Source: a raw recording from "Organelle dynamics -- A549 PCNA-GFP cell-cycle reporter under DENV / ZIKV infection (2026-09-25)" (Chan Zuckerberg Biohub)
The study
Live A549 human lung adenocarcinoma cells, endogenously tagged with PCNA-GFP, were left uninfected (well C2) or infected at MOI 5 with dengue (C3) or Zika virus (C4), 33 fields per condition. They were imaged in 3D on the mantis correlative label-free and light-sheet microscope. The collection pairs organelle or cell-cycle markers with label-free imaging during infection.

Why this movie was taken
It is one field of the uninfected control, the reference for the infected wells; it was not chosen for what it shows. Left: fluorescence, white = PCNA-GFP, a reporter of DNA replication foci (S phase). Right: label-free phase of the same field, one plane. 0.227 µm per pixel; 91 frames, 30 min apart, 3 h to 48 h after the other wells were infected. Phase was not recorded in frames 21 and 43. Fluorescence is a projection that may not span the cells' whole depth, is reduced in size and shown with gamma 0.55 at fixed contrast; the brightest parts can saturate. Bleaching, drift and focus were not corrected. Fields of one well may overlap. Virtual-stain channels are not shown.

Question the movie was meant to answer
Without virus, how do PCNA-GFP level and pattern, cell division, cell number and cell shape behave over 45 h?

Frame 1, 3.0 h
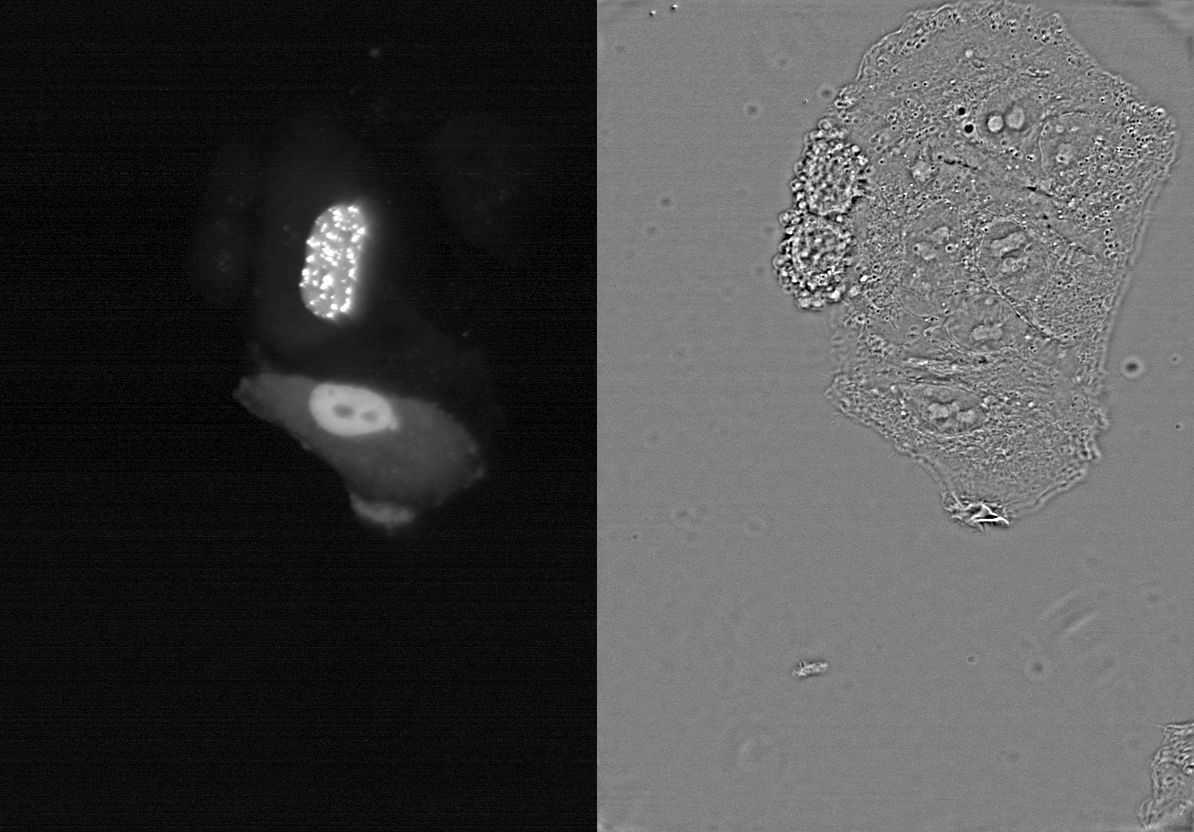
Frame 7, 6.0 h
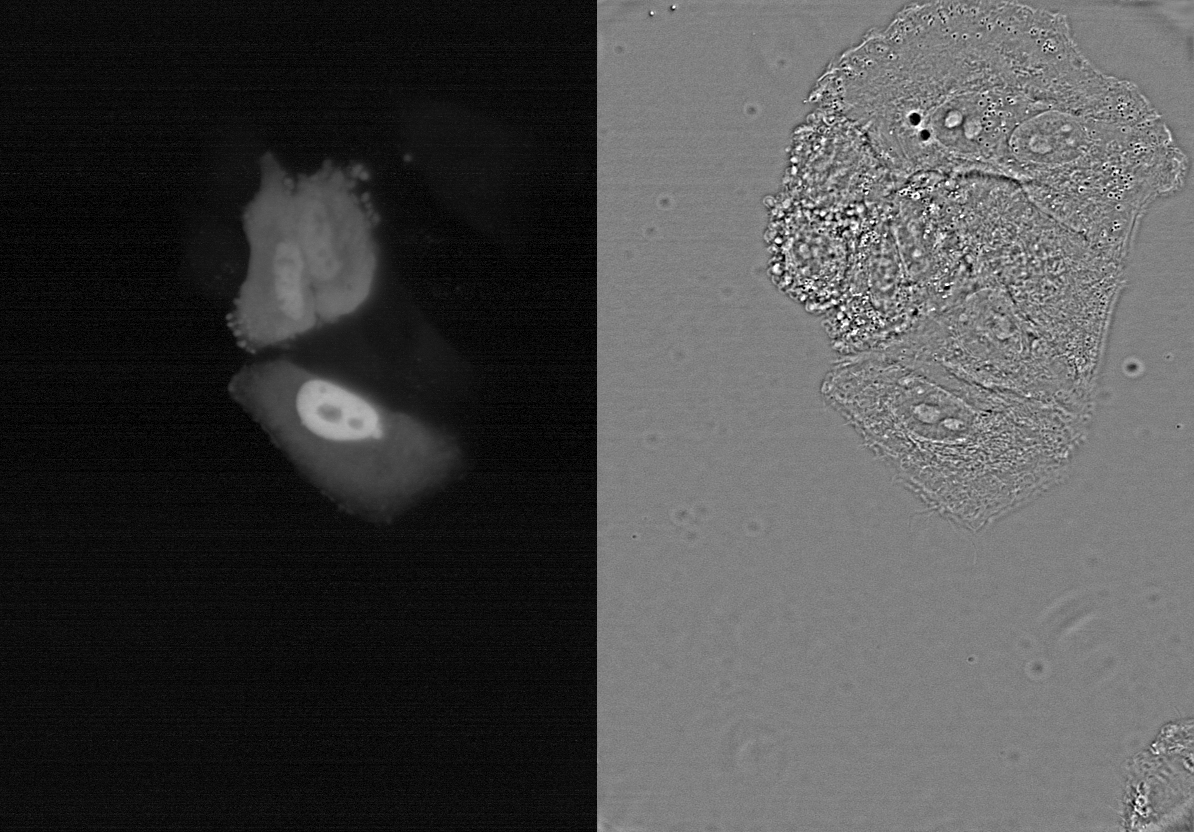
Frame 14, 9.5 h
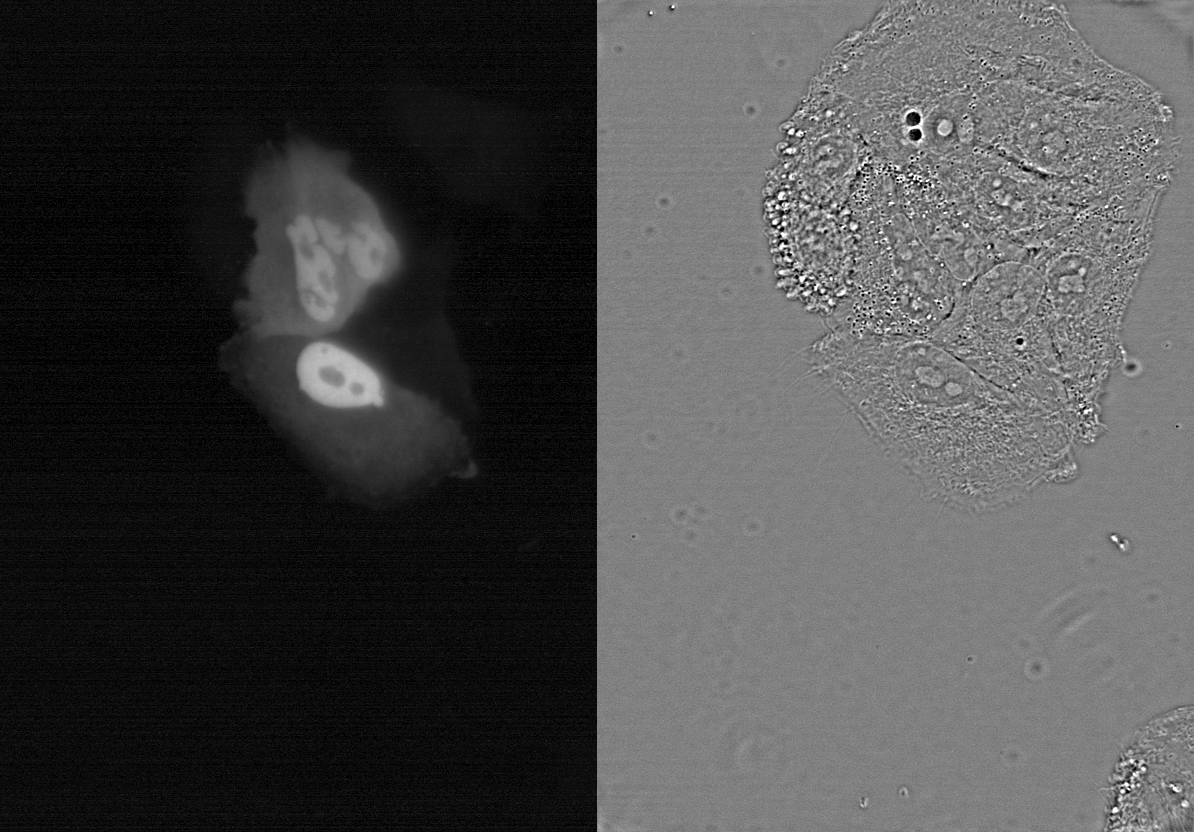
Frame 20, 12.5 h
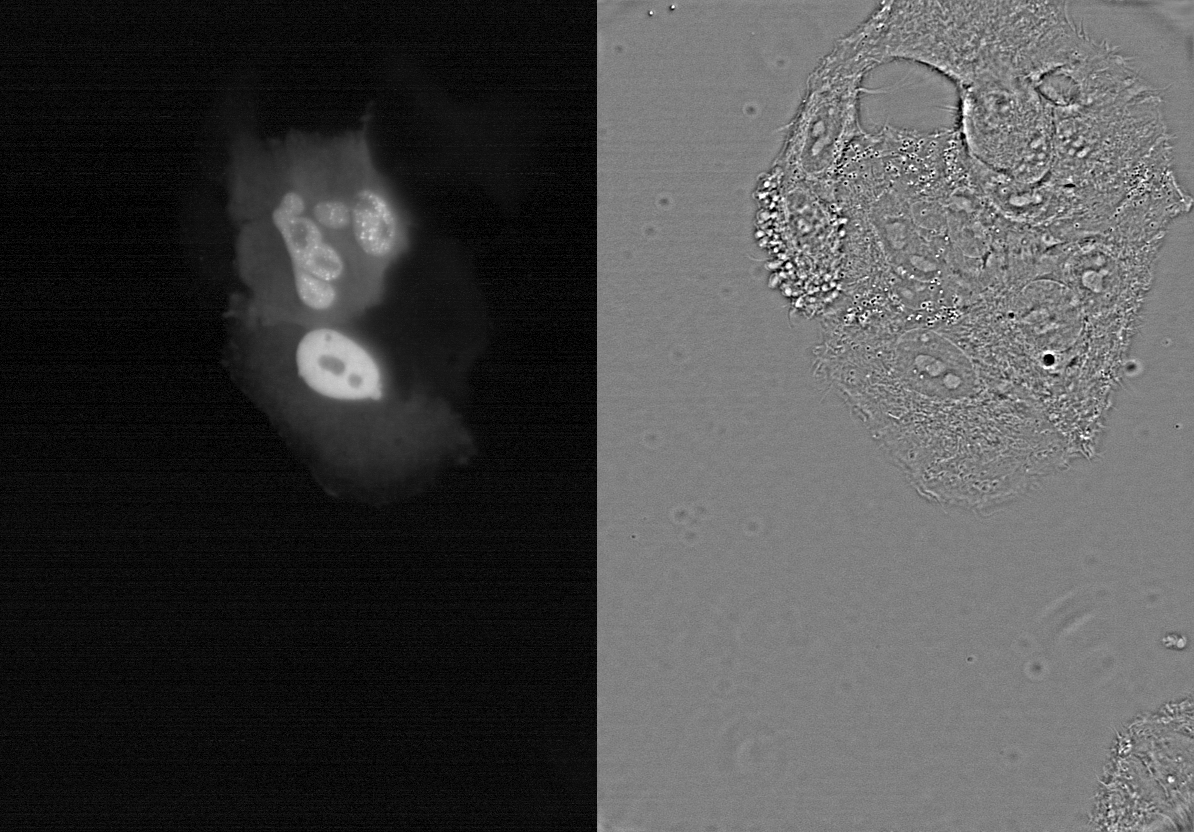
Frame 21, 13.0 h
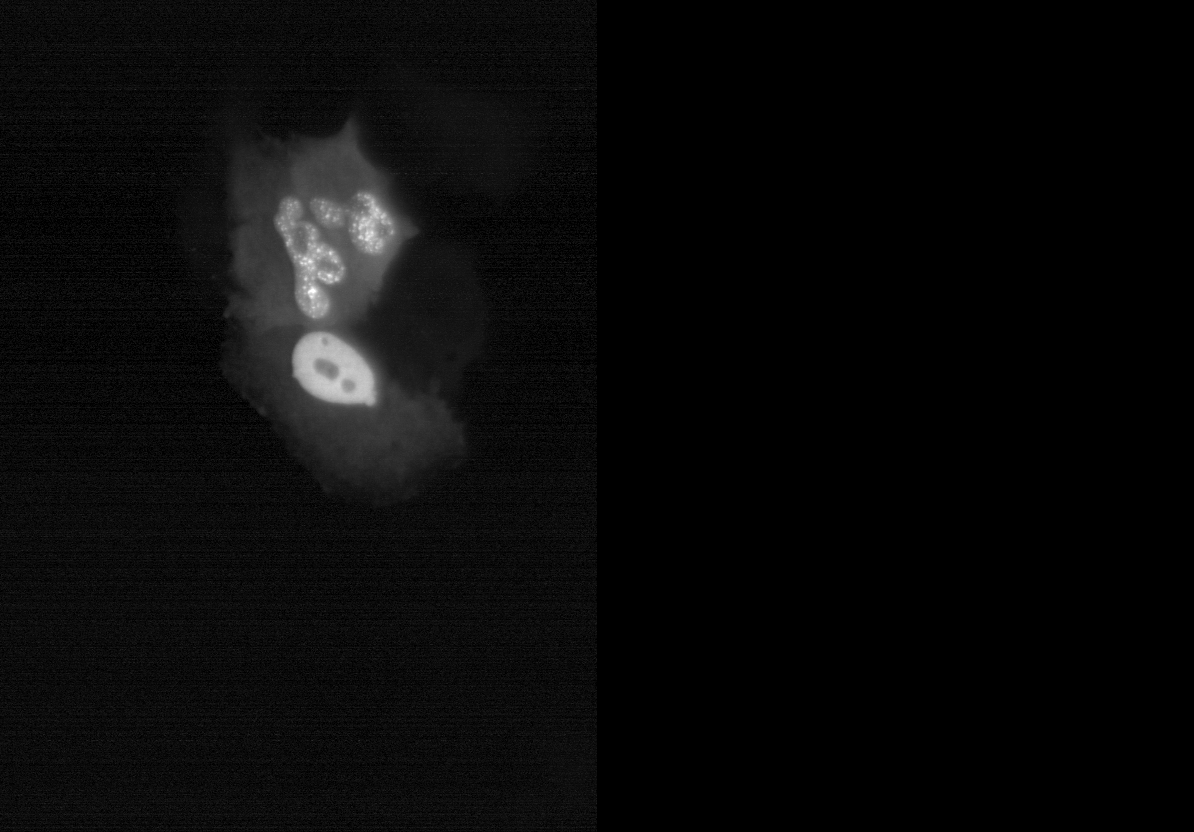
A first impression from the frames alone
Residual cytoplasmic PCNA may separate G1 from G2 when the nucleus has no foci. Seen: in focus-free G1 (3-15 h) the lower cell's cytoplasm is plainly visible around a bright nucleus. Through S phase it dims, and in focus-free G2 (33-39 h) it is almost lost although nuclear PCNA stays bright. In the upper lineage, early-G1 cytoplasm is bright and falls as replication proceeds. Signal fills the lower cell again at mitosis (40 h), so bleaching alone does not explain the loss. Inference: PCNA moves largely one way into the nucleus from mitosis to the next mitosis, so nuclear-to-cytoplasmic ratio acts as a cycle-long clock that could resolve the G1/G2 ambiguity of pattern-based staging.

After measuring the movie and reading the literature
PCNA contrast rises between G1 and G2
In ten of ten measured uninfected lung cancer cells, the replication protein PCNA was more concentrated in the nucleus relative to the cytoplasm after DNA copying than just before it, but the change levels off or varies too much between cells to serve as a clock.

The tests that would settle the claim are missing: no DNA content or FUCCI, no 3D volumes, and no way to separate transport from synthesis and degradation. The one-way transport is therefore untested, and the clock was tested and not supported.

What was seen is sound. In the lower founder cell the cytoplasm near the nucleus fell from 0.0925 to 0.0185 while the nucleus stayed bright, so the ratio rose from 4.8 to 28. The fall began in G1 and flattened by about 27-30 h. Between frames 16 and 62 the phase outline of the measured wedge hardly grew while signal fell over fourfold; before and after that it did grow, so spreading may add to the fall. Bleaching is unlikely, because younger cells in the same late frames have bright cytoplasm and signal returns at division.

Across five uninfected fields of one well, the ratio was higher in G2 than in late G1 in 10 of 10 hand-picked cells, median 2.4-fold. The routes differ: the cytoplasm fell by more than 30% in 6 of 10, changed by 18% or less in 3 and rose in 1, while the nuclear sum rose in all ten.

Several results go against the first reader's reading. From mid S to G2 the ratio was flat in 3 of 10 cells and fell in 1; in one cell, o5A, it fell through G1. As a G1/G2 test on cells left out, the ratio scored AUC 0.91, nuclear area 0.87 and nuclear sum 0.84, and the ratio was at chance in 2 of 10 cells. The gain is small and unproven.

Could the display have produced it? The projection does not conserve signal: the total halves at metaphase. Thin cytoplasm may be under-represented, nuclear glare caps the ratio near 30, and neighbours contaminate some rings. These affect size and plateau. They do not easily explain the same direction in ten cells at different clock times. Gamma was undone; S-phase saturation does not affect the focus-free comparison.

No paper accompanies the record. The nearest opened paper states that PCNA returns from cytoplasm to nucleus in G1, and nuclear PCNA rise and plateau are known. What remains new is the per-cell ratio in A549 and this small comparison. My abstract-level searches cannot exclude earlier reports. The claim covers only the ten uninfected A549 cells counted. The next test is a 3D ratio against DNA content, asking whether it adds to nuclear size.

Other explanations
1. Thinning or spreading alone: about 10% for the lower cell. Wedge area was flat over frames 16-62 while signal fell over fourfold; height is untested and spreading could add to the early fall. Not tested in the other nine cells.

2. Photobleaching alone: about 2%. Nuclei stay bright, G1 cells at the same late times have bright cytoplasm, and signal returns at mitosis.

3. Nuclear synthesis and growth as the main cause, with little transport of existing PCNA: about 35% as a major contributor. Nuclear sum rises in 10 of 10 cells (1.3-2.2-fold), and o3C, o4A and o5B raise N/C while losing at most 18% of cytoplasmic signal. It needs loss or degradation of cytoplasmic PCNA to explain the roughly threefold falls in the lower cell, o3B and o4D.

4. Neighbour overlap: real in o4C, where crowding cells probably raise the ring signal. This lowers N/C. In late-G1 cells with bright neighbours it could lower the G1 value and exaggerate the rise; neighbour-free sectors limit but do not remove this.

5. Projection or focus: see full report. It can change the size of the effect; unlikely to give the same direction in ten cells at different clock times.

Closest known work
Nearest: PMC4440926 (opened at passages), PCNA chromobody in zebrafish and HeLa. It states that after division the signal relocalises to the cytoplasm, from where PCNA is actively transported back into the nucleus during G1. Same core biology; differs in using a chromobody and, in the passages read, gives no N/C time course or G1/G2 test.

PMC5464964 (opened): endogenous mRuby-PCNA in RPE-1. Nuclear level is low in G1, rises at S onset and drops at envelope breakdown; stages are called from nuclear level, granularity and tracking. Cytoplasmic PCNA is not used in the text read.

PMC11311332 (opened at passages): PCNA-mCherry in HeLa; mean intensity rises through G1 into S and plateaus in G2. No cytoplasmic ratio in the passages read.

PMC4448323 (opened at passages): PCNA-pattern classifier; PCNA is evenly nuclear in both G1 and G2, the ambiguity named here.

PMC5977546 (opened at passages): C. elegans embryo PCN-1 is nuclear in S and cytoplasmic otherwise.

Left as new: only the per-cell N/C measurement in A549 and the small G1/G2 comparison with nuclear size and level.

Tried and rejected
The first tracker merged nuclei and was discarded; the second fixed it. Full-ring sampling was contaminated by neighbours, so sectors were used for most cells. Cells were hand-picked for isolation. o2B (early tracking failed) and o3A (no full G1) were left out of the statistics, though both show the same fall over the part tracked; o3D and o4B were lost. o2A enters late G1 with two usable frames. The 22-40 px ring gave AUC 0.88, lower than the 0.95 of the inner ring on per-cell medians. Choice of ring and sectors was not blinded. Mass balance across mitosis was rejected. A check stopped on missing values before the classifier; a check completed it. In the dengue field one cell lost clear foci after about frame 42 yet kept bright cytoplasm to frame 91, a possible misclassification, not quantified.

